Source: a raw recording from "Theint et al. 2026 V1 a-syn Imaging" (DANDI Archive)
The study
The authors inject primary visual cortex (V1) of Thy1-jRGECO1a mice with alpha-synuclein pre-formed fibrils, which seed aggregates like those in Lewy body dementias, or with a control solution. They then image the awake mice through a cranial window over the following months, at rest and during visual stimulation.

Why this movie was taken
It is one of many recordings collected to compare neuronal activity between treatments and times. This one shows spontaneous activity in upper-layer V1 of an awake, head-fixed mouse facing a black screen, 3 months after injection. The file does not say which injection it got. Left panel: two-photon fluorescence of jRGECO1a, a red calcium indicator that brightens when neurons and their processes fire; it does not report aggregates. Right panel: same field, rise above each pixel's 30th percentile in this clip (dF/F), black 0% to white +64%; faint flickering grain is photon noise. Pixels 1.1 µm, each panel about 0.4 mm wide. The clip is a 59.6 s excerpt of a longer recording, 150 frames, 0.4 s apart, each averaging four raw frames, so fast events are blurred. Frames were rigidly aligned (shifts up to 16 raw px); motion in depth and bleaching are uncorrected. No stimulus events are recorded.

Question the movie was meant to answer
Which neurons are active without visual stimulation, how often, and are they active together or separately?

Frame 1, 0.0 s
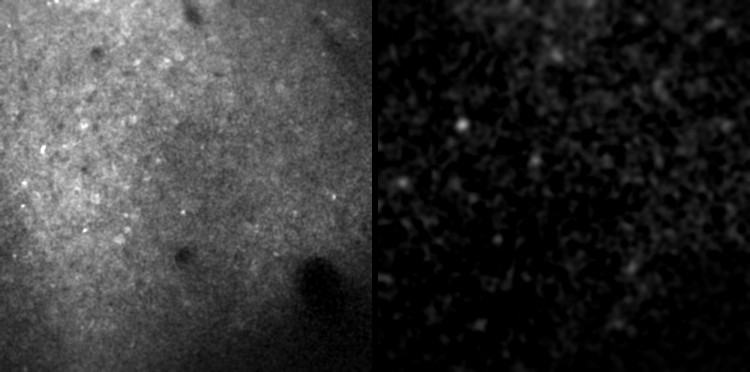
Upper-layer V1 is a dense sheet of pyramidal neurons wired to their neighbours, interneurons, thalamus and other cortical areas. The Thy1 promoter drives jRGECO1a mainly in excitatory neurons. When such a cell spikes, voltage-gated channels admit calcium, the indicator brightens, and the signal falls as calcium is pumped out. In Thy1-jRGECO1a mice that fall is fast, with a half-decay near 0.15 s in V1 neurons (PMC6181368), so a cell that stays bright for a second or more is probably still spiking. Cell bodies are embedded in neuropil, the mesh of dendrites and axons whose summed fluorescence probably makes most of the diffuse haze here. The rounded dark gaps, the largest about 50 µm across, are probably blood vessels or their shadows. A few small, sharp points could be processes, or granules that would not follow spiking.

With only a black screen, firing must come largely from recurrent circuits and the animal's internal and behavioural state. The study asks whether seeded alpha-synuclein alters this activity; this animal's treatment is not given, so no effect can be read from it.

At this moment the network is mostly quiet. One soma-sized spot stands clearly above its own baseline and coincides with a bright cell, so a neuron there has probably just fired. Two or three others are weakly elevated, and the neuropil shows no broad rise. A single frame cannot show whether these cells are rising or decaying, or whether they are coupled.

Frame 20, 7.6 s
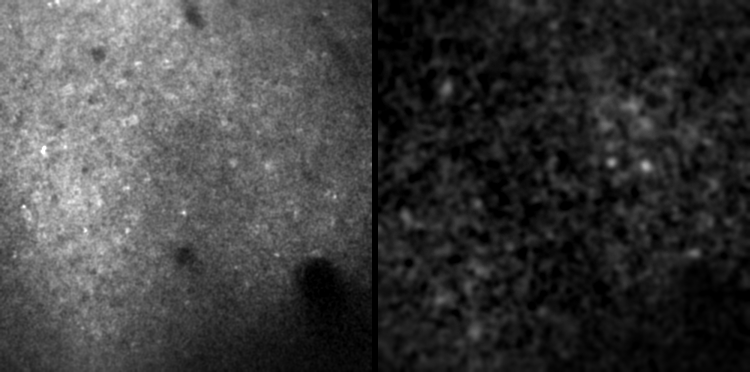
The network has moved from scattered firing by single cells to a brief neuropil rise across the field with a stronger local focus. The neuron that stood out at the start was near baseline by 1.2 s. Another then outshone it, staying bright from 0.8 to 2.0 s and rising again, more weakly, near 4.8 s. Because calcium signals fade within a few tenths of a second in these mice, that neuron must have kept spiking for about a second. Otherwise one or two different soma-sized spots stood out at a time, mostly without a shared rise.

From 7.2 s neuropil fluorescence lifts over the whole field. In one patch about 100 µm across, quiet 0.8 s before, the rise at 7.6 s is about twice as large, and two neurons roughly 40 µm apart brighten there. Shared excitatory input probably reaches the dendrites everywhere while local recurrent connections help only a few cells to fire. The order of firing is unresolved. The fine points keep their sharpness, so depth motion is an unlikely cause.

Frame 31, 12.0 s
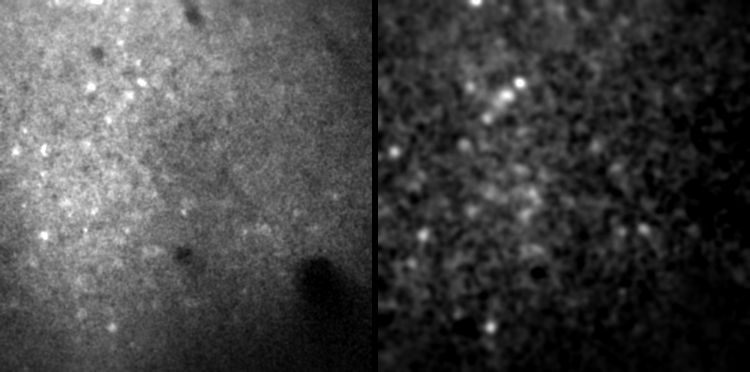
By 12.0 s upper-layer V1 has moved from sparse firing into a broader co-active episode in which the neuropil led. The earlier local pair was short-lived: both neurons were near baseline by 8.4 s. Over the next two seconds only a few scattered, mostly different cells stood out at a time, and neuropil fluorescence was lowest at 9.6 s. At 10.8 s the neuropil jumped to about the level it has now, with only a few somata raised; one of these is still bright at 12.0 s. More neurons followed from 11.6 s, including one end of a row. At 12.0 s roughly ten soma-sized spots are elevated across some 350 µm, including three in that row, which spans about 50 µm.

Neurons this far apart probably share an input, such as a change in arousal or movement, with local connections deciding which of them spike; behaviour is not shown. The plane held at the neuropil onset, but at 12.0 s about a tenth of the sharp points dim and the outline of the large dark gap changes. A shift in depth may therefore add some cells to this particular frame.

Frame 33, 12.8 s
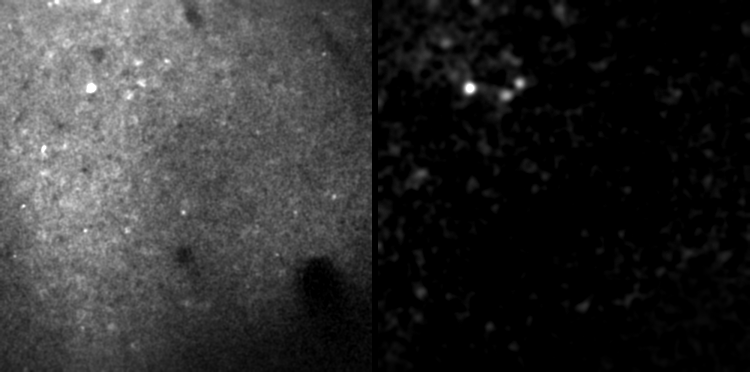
The broad episode has subsided within 0.8 s, leaving three active neurons within about 60 µm of one another. One of them, only moderately raised at 12.0 s, brightens through 12.4 s to become the strongest cell at 12.8 s, so it probably kept spiking. Its outer neighbour, about 50 µm away, holds steady above its surroundings, which in an indicator this fast also means continued firing. The cell between them, about 20 µm from that neighbour, begins to fade, and the third cell of their row drops through 12.4 s to baseline. Rising, steady and falling neighbours are hard to explain by a common depth shift and suggest staggered activity, perhaps shared drive with different burst lengths. The lag of several hundred milliseconds is too long for a single synaptic delay.

Elsewhere neuropil signal falls and most other cells go dark, as calcium clearance can do within a frame or two. The fine points that dimmed at 12.0 s are back, so the original plane has returned, and part of that frame's co-activity may have been displacement. The neuropil rise that began before the shift still supports a real shared event.

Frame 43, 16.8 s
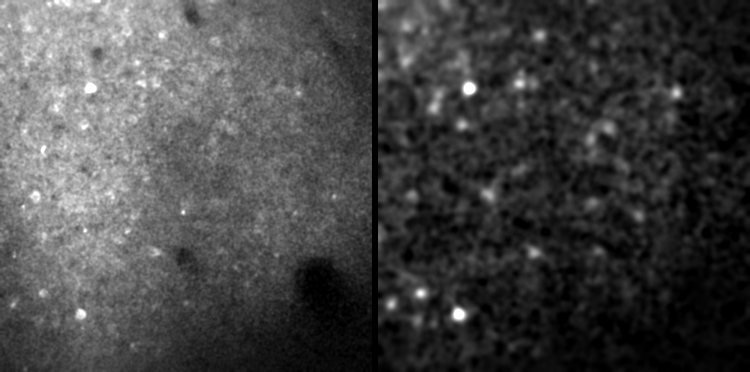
Upper-layer V1 has gone from sparse, cell-by-cell firing to another broad rise at 16.8 s. First the local trio separated: its leader stayed strong to 13.2 s and fell by more than a third at 13.6 s, its middle cell went dark, and the outermost neighbour stayed raised throughout. With calcium cleared within tenths of a second, these two neurons must have been firing repeatedly for several seconds, and their unequal courses support separate bursts within the group.

At 15.6-16.0 s neuropil and several scattered cells rose, most in the part of the field toward the large dark gap, then eased at 16.4 s. At 16.8 s a larger rise arrives, now strongest in the opposite part of the tissue. About 17 neurons are raised, against about six one frame before, including the trio's leader and a cell about 250 µm away.

A field-wide change in drive, perhaps arousal or movement, could raise excitability while local circuits determine which cells spike. The different location of the two rises suggests two successive inputs rather than one smooth build-up. The fine points keep their contrast at 16.8 s, so this is good evidence of real co-activity.

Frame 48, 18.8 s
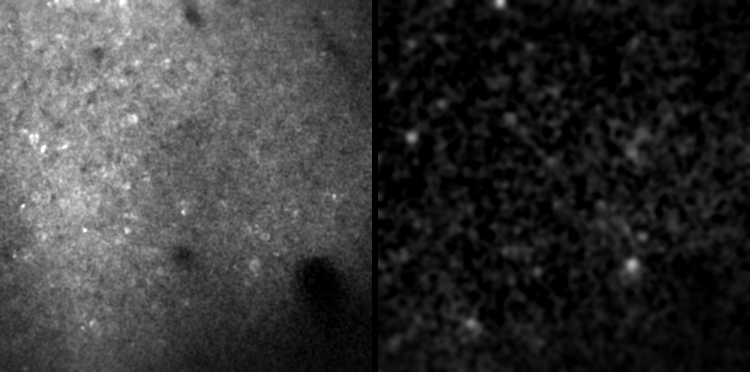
The broad episode lasts into 17.2 s and then ends unevenly: neuropil activity drops to a low plateau by 18.0 s while different neurons take brief turns. One of the brightest neurons from 16.8 s is down to about a third by 17.2 s; another, and the leader of the earlier trio, hold their signal at 17.2 s and lose about half by 17.6 s. Steps of this size are what calcium clearance gives in these mice, so they probably mark different burst ends.

At 17.2 s about four spots light up in a row roughly 55 µm long. The middle ones were partly raised before and vanish first, whereas one end brightens further at 17.6 s as another neuron nearby turns on and lasts to 18.0 s. This staggering resembles the earlier trio and probably reflects uneven bursts within a shared local input.

The fine points stay sharp, so the turnover of active cells is probably real. By 18.8 s sparse firing resumes: a new neuron brightens near the large dark gap, and another, raised at 17.6 s, reappears.

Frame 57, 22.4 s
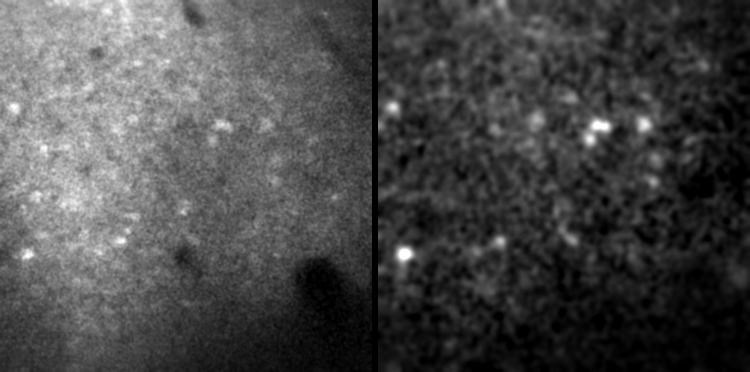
Upper-layer V1 falls to its quietest state so far, fires sparsely, and then enters a broad rise while the tissue starts to move. By 20.0 s almost no soma or neuropil is raised. At 20.4 s one neuron flashes very brightly by itself, about 220 µm from a second bright cell toward the large dark gap, with one weaker cell between; two of these and a cell near the edge remain raised at 20.8 s. The first neuron loses about half its signal in 0.4 s, as calcium clearance predicts.

At 21.2 s about a sixth of the fine points vanish, the first clear displacement since 12.0 s, and a mostly different set of cells appears. Neuropil climbs from 21.2 s onward. By 22.4 s the rise is field-wide: three spots within about 20 µm, another about 45 µm away and one roughly 250 µm off are all strong, but fine points blur again. One edge cell appears at 21.2 s, vanishes as the points return, then reappears, so it may lie just off-plane.

The animal probably began to move, which could both drive activity, through arousal, and exaggerate its synchrony. Displacement here starts no later than the neuropil rise, unlike 16.8 s, when the plane held.

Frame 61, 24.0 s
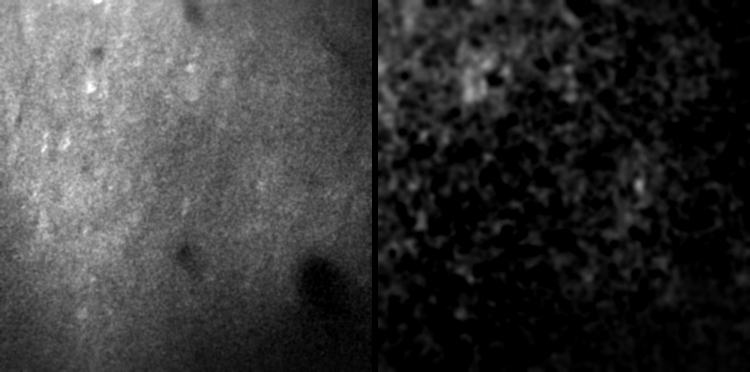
Neurons and neuropil keep brightening through 23.2 s while the tissue moves, until V1's activity can no longer be followed. At 22.8 s about a third of the fine points are lost. The bright pair nevertheless stays raised from 22.4 to 23.2 s while its lower neighbour fades, a neuron about 45 µm away turns on by 22.8 s and stays strong, and another about 50 µm beyond it joins at 23.2 s along with several distant cells. Cells that persist through changing focus, as these do, are the better candidates for real firing, probably under a shared drive with staggered recruitment. At 23.2 s many points have returned, but about an eighth are still missing, so the count of newly appearing cells is uncertain.

At 23.6 s cells smear, and by 24.0 s points are streaked or doubled, half are lost, fluorescence drops across most of the field, and nearly all the active cells disappear. Calcium clearance would not blur stable points, so this is not evidence of silencing. The animal probably made a vigorous movement that had begun before this, perhaps as part of an arousal change that also drove the neurons, though behaviour is not shown.

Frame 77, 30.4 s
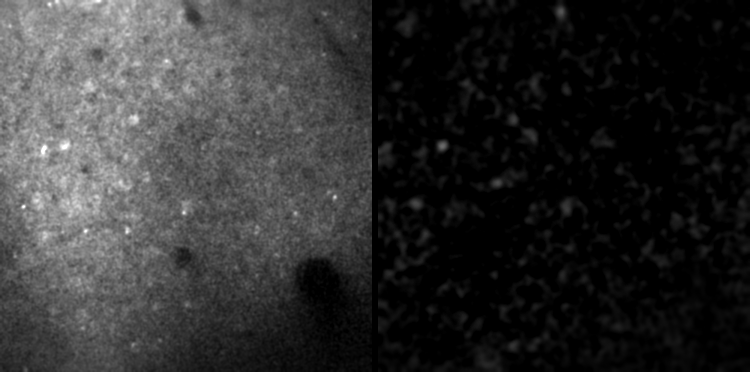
After the disruption, upper-layer V1 shows a broad rise that outlasts the movement, then activity in a small local group, and by 30.4 s it is nearly quiet. At 24.4 s, when most fine points briefly return, several of the neurons bright at 23.2 s are still raised, so they probably kept firing or fired again. Points are lost again at 24.8-25.2 s. At 25.6 s they are sharp, and neuropil is still high across the field with a neuron near the large dark gap strongly active. Broad activity on a restored plane cannot be blamed on displacement, and fits a period of raised arousal after movement. By 26.0 s the neuropil has dropped; a row of cells spanning about 70 µm takes turns, and it and the neuron near the gap have subsided by 27.2 s.

Three neurons within about 45 µm show separate firing. One is already raised at 26.0 s and weak at 27.2 s, when the other two are up; all three are raised at 28.4 s. Two strengthen by 29.2 s, and only one remains faintly raised at 30.4 s. Shared local input with unequal, repeated bursts probably explains this better than a single synchronous event.

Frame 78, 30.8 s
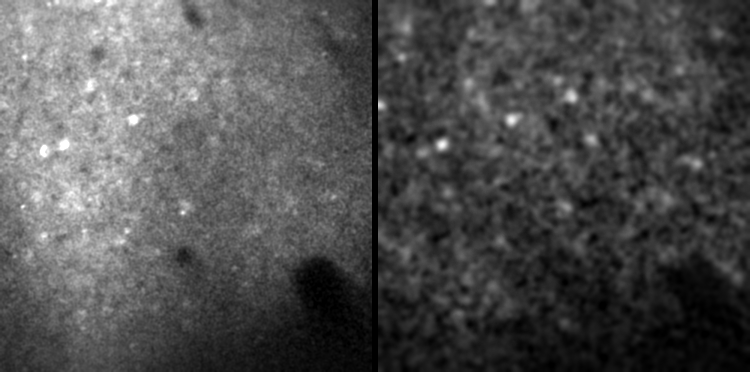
Upper-layer V1 jumps from near quiet into a broad neuropil rise within one 0.4 s step, while the imaged plane stays nearly in place. Fluorescence lifts by a similar fraction, about 15% over its usual level, in bright and dim parts of the tissue but scarcely inside the large dark gap, and about seven soma-sized spots stand out over some 350 µm. The two strongest, about 80 µm apart, match neurons already raised at 30.0-30.4 s, so renewed firing there is likely; several others appear without a visible precursor.

A sudden, field-wide rise dominated by neuropil suggests a volley reaching the dendrites and axons of the whole area, with only a few neurons driven to strong firing. In V1, neuropil fluctuations are known to be coherent across the cortical surface (PMC5519560). The source may be arousal, movement or input from other areas; none is recorded here.

More than nine in ten fine points keep their contrast. A slight defocus may soften some of them, but a shift large enough to create this rise should have hidden many, as it did at 22.8-24.0 s.

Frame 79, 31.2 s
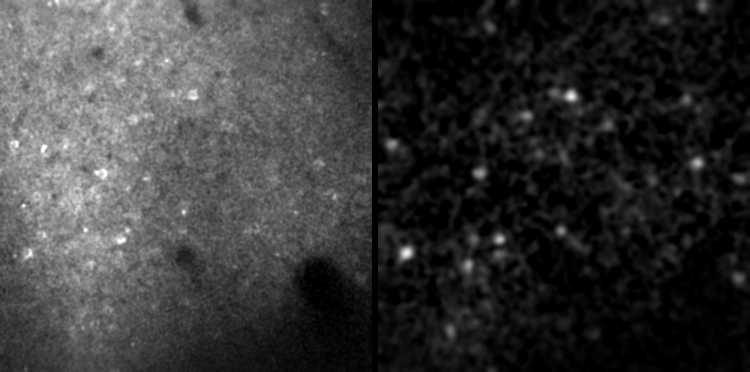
The neuropil volley ends within one 0.4 s step, but more neurons are firing, not fewer. In Thy1-jRGECO1a mice the calcium signal halves in about 0.15 s (PMC6181368), so a brief synchronous input can fade this fast without any movement, and the fine points are sharp.

Two neurons about 150 µm apart that were raised during the volley grow stronger. The two strongest cells from 30.8 s are back near baseline, as expected when a short burst ends. Several others turn on now, including a strong one near the edge of the field and a group within about 45 µm nearer the middle. About eleven neurons are raised across the field, slightly more than during the volley itself.

The volley may have left the circuit more excitable, so that some neurons reached threshold late or kept firing through recurrent input; a chance overlap with ordinary sparse firing is also possible. The loss of the first pair while others strengthen suggests that the drive did not act on all cells alike.

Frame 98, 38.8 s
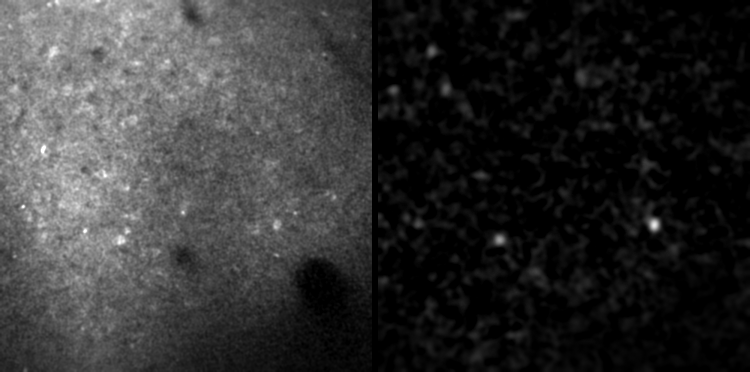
Upper-layer V1 settles back to sparse firing, reaching a very quiet state at 32.8 s, with a few neurons active repeatedly and only mild neuropil rises, the clearest at 34.4 s. One neuron near the middle of the brighter tissue fires in three bouts: from 31.2 to 32.4 s, at 33.6-34.0 s, and at 37.6 s, when it is the strongest cell. It is near baseline at 33.2 s and from 34.8 to 36.8 s, and weak again by 38.8 s, as expected for separate spike bursts with calcium cleared between them.

A second neuron about 95 µm away, toward the field edge, overlaps it at 32.4 s but is silent at 33.6-34.0 s. In the last bout it fires first, peaking at 37.2 s and already halved when the first neuron peaks at 37.6 s. They may share input without being locked together, though two near-coincidences could be chance. Near the large dark gap, cells within about 35 µm of one another take turns, peaking at 35.2, 35.6 and 38.8 s, one of them firing again at 37.2-37.6 s, which again argues against neighbours firing as a block. The other neuron raised now was among those active at 31.2 s and fired strongly at 36.0 s, so it too is repeatedly active.

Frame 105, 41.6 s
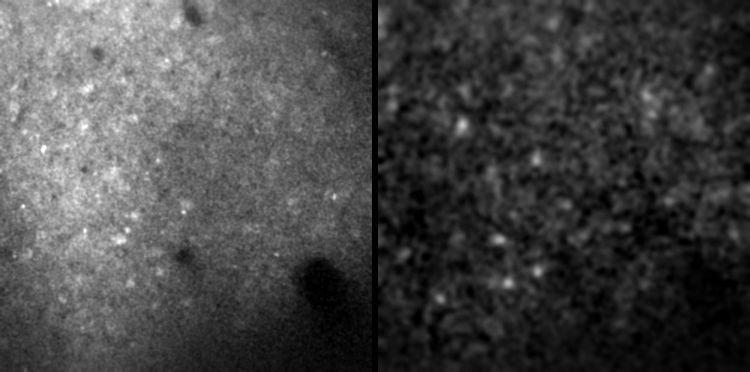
Upper-layer V1 stays quiet apart from single neurons for over two seconds, then neuropil activity rises across much of the field in one step at 41.6 s. The strong neuron near the large dark gap falls to about a third by 39.2 s and is dark by 39.6 s, so its calcium had cleared. The other neuron active at 38.8 s fades to 39.6 s, stays raised from 40.0 to 40.8 s, dips at 41.2 s and is up again now, so it fires in repeated bursts while its surroundings are quiet. One further neuron flashes alone at 40.4 s and is dark in the next frame.

At 41.6 s the repeating neuron and roughly seven other spots stand out across some 300 µm. A cell about 55 µm away had been faintly raised earlier, whereas most had no clear precursor. Almost all fine points stay sharp, so depth motion is an unlikely cause. As at 30.8 s, the rise is mostly in neuropil, which suggests a brief input shared by the whole area, perhaps linked to arousal, that brings only a small fraction of neurons to fire.

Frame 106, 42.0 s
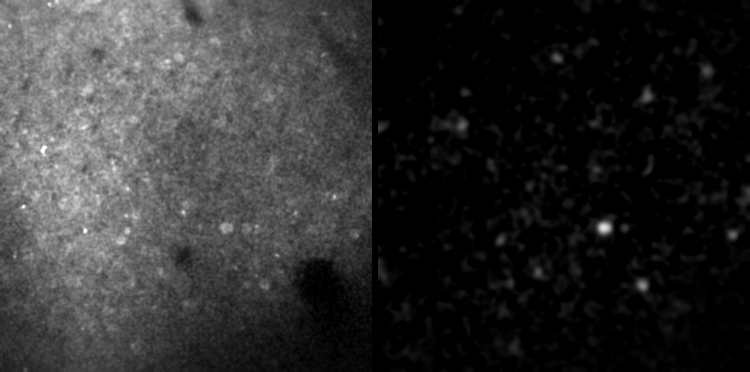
V1's neuropil volley at 41.6 s is over within one 0.4 s step, leaving one strongly raised neuron and a handful of weaker ones. Calcium clears fast enough in these mice for a brief shared input to end this abruptly, and the fine points remain sharp through the change, so the volley was probably real.

The strongest neuron now appears as a distinct round soma and was only faintly raised at 41.6 s, so it probably fired its main burst as the neuropil signal was falling. Another cell about 75 µm away near the large dark gap also turns on late. As after 30.8 s, some neurons peak one frame behind the volley, perhaps because they reach threshold only after summed or recurrent input, though two late cells could also be ordinary sparse firing.

Two cells in the upper part of the tissue stay raised, one at about the same level and one weaker, and one or two of the other cells bright at 41.6 s persist more faintly. Most of the rest, including two scattered cells without a precursor, are dark or much weaker, so their firing was brief.

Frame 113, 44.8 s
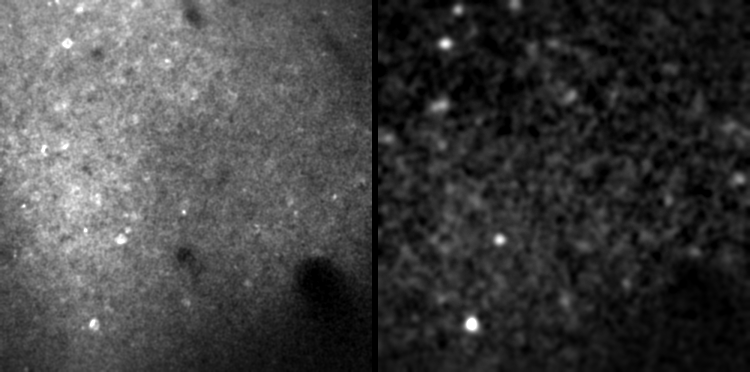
Upper-layer V1 passes from a few neurons taking turns to about a dozen scattered neurons active together by 44.8 s. The strongest cell at 42.0 s fades in steps and is near baseline by 43.6 s. Its companion near the large dark gap is dark by 42.4 s, when a different cell about 20 µm from it is raised for two frames, so these neighbours fire in turn. Meanwhile the repeatedly active neuron that was raised at 41.6 s, about 115 µm from the strongest cell, fires strongly from 42.4 to 43.2 s, is weak at 44.0-44.4 s and returns at 44.8 s. With calcium cleared in tenths of a second, its level signal over three frames means sustained spiking.

Two other cells, roughly 300 µm apart, strengthen together from 44.4 s, one from a weak and one from a moderate level, and are strong at 44.8 s while neuropil lifts mildly. Both show bright rims around darker centres, as expected when indicator fills cytoplasm but is largely excluded from the nucleus. Their shared rise on a plane where the fine points stay sharp suggests common drive, though one coincidence does not establish it.

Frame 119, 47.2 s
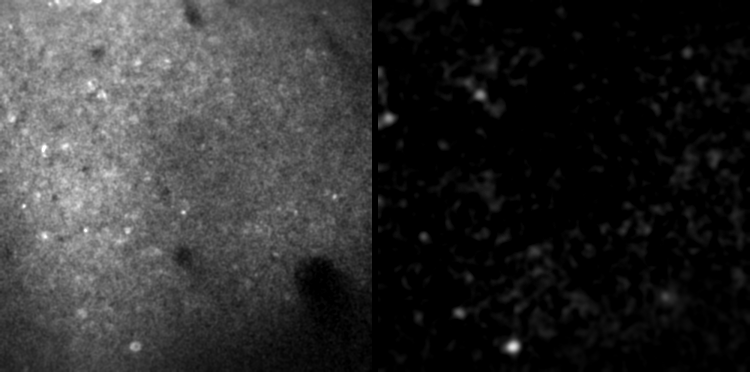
V1's mild shared rise dissolves, and neurons across the field fire mostly in turn. The two distant cells that rose together at 44.8 s part at once: the upper one falls to about a third within 0.4 s, as clearance after a short burst predicts in these mice. The lower one stays as bright for another 0.4 s, so it kept firing, then drops to about a third by 45.6 s. Shared onset with different burst lengths fits a common drive acting on cells of unequal excitability.

The neuron whose bout began at 44.8 s stays strong through 46.0 s, then is halved by 46.4 s, suggesting more than a second of sustained firing. Others take brief turns: one far toward the upper edge flashes at 46.0 s, an edge neuron peaks at 46.4 s, and another, roughly 115 µm from it, peaks at 46.8 s with a diffuse local rise around it, probably neighbouring cells and processes sharing input.

By 47.2 s neuropil is quiet and a different neuron, about 55 µm from the faded lower cell, shows a bright cytoplasmic ring. It was only slightly raised one frame earlier, so it has probably just fired.

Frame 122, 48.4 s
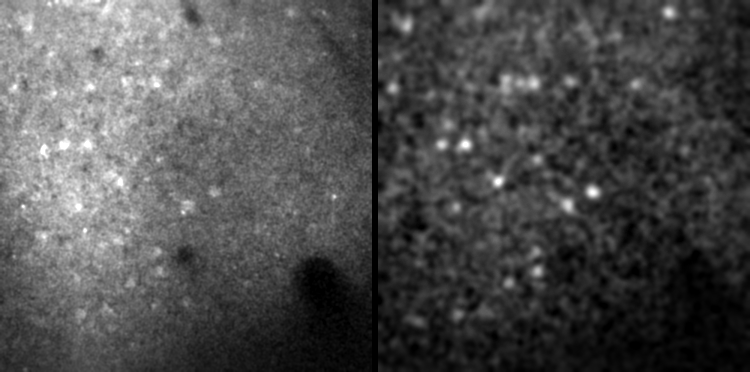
Upper-layer V1 goes from near silence to its broadest co-activity so far in two steps. The ringed neuron from 47.2 s fades over about 1.2 s, slower than the indicator alone, so it probably fired a little longer. At 47.6 s the rest of the field is almost dark.

At 48.0 s neuropil is already rising and four neurons become very bright, two of them about 70 µm apart. By 48.4 s neuropil is up across the tissue and about 19 neurons are raised, mostly a different set, including three spots in a row spanning about 30 µm. One of the first four stays bright, two are halved and one is nearly gone, as expected if their bursts ended and calcium cleared.

Such turnover within 0.4 s suggests that a shared drive, perhaps arousal, recruits neurons in succession, with local excitation and inhibition setting who fires when. Ninety-seven percent of the fine points keep their contrast, so depth motion is unlikely to explain either the rise or the turnover, though a small shift could still add or remove a cell or two.

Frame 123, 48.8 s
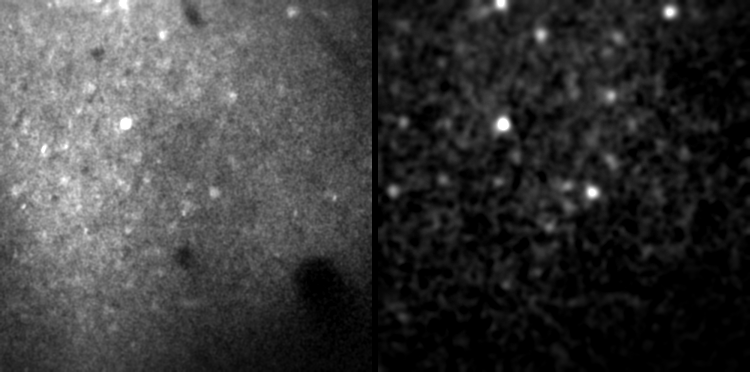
The broad rise subsides over the next frame, with neuropil falling by more than half and about a dozen neurons still raised. The three-spot row and the two bright cells to its lower left fall to weak levels or baseline, a drop that calcium clearance in these mice allows within 0.4 s.

Two neurons about 215 µm apart, one near the upper edge and one in the middle of the field, were bright at 48.4 s and are as strong or stronger now, so they keep firing while the others stop. They may share input, though one overlap does not establish coupling.

About 120 µm from the middle cell, a neuron that was silent through the volley is now among the brightest, a compact round soma, and others nearer the upper edge also turn on. Late cells followed the volleys at 30.8 and 41.6 s too, so a broad input may recruit some neurons only after a delay, perhaps through recurrent excitation or release from inhibition. The fine points are slightly softer here, so a small change of focus could still contribute to a few of these new cells.

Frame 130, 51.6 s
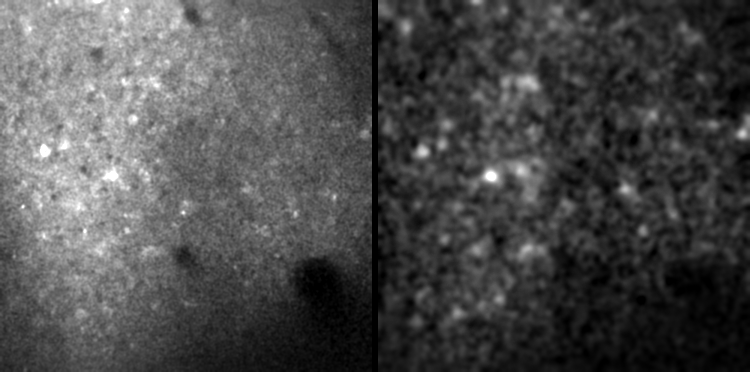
Upper-layer V1 falls almost silent, then climbs to another broad rise by 51.6 s. The compact soma from 48.8 s falls to about two thirds by 49.2 s and is near baseline at 49.6 s, and the middle cell is below half at 49.2 s; both courses fit calcium clearing after real bursts. At 49.6 s two neurons about 250 µm apart stand out against nearly dark neuropil, and neither is still raised at 50.4 s.

The climb is not smooth: neuropil lifts briefly at 50.0 s, falls at 50.4 s, then builds from 50.8 to 51.6 s, partly as soft patches a few tens of micrometres wide, probably active processes or out-of-focus neurons. The strongest neuron at 51.6 s was already weakly raised at 50.8 s and brightens with haze beside it, while a cell about 75 µm away stays raised from 50.8 s.

Repeated rises that grow over about a second suggest waxing shared drive, perhaps arousal, rather than a single volley like 30.8 or 41.6 s. The fine points hold at 51.6 s, so displacement is an unlikely cause.

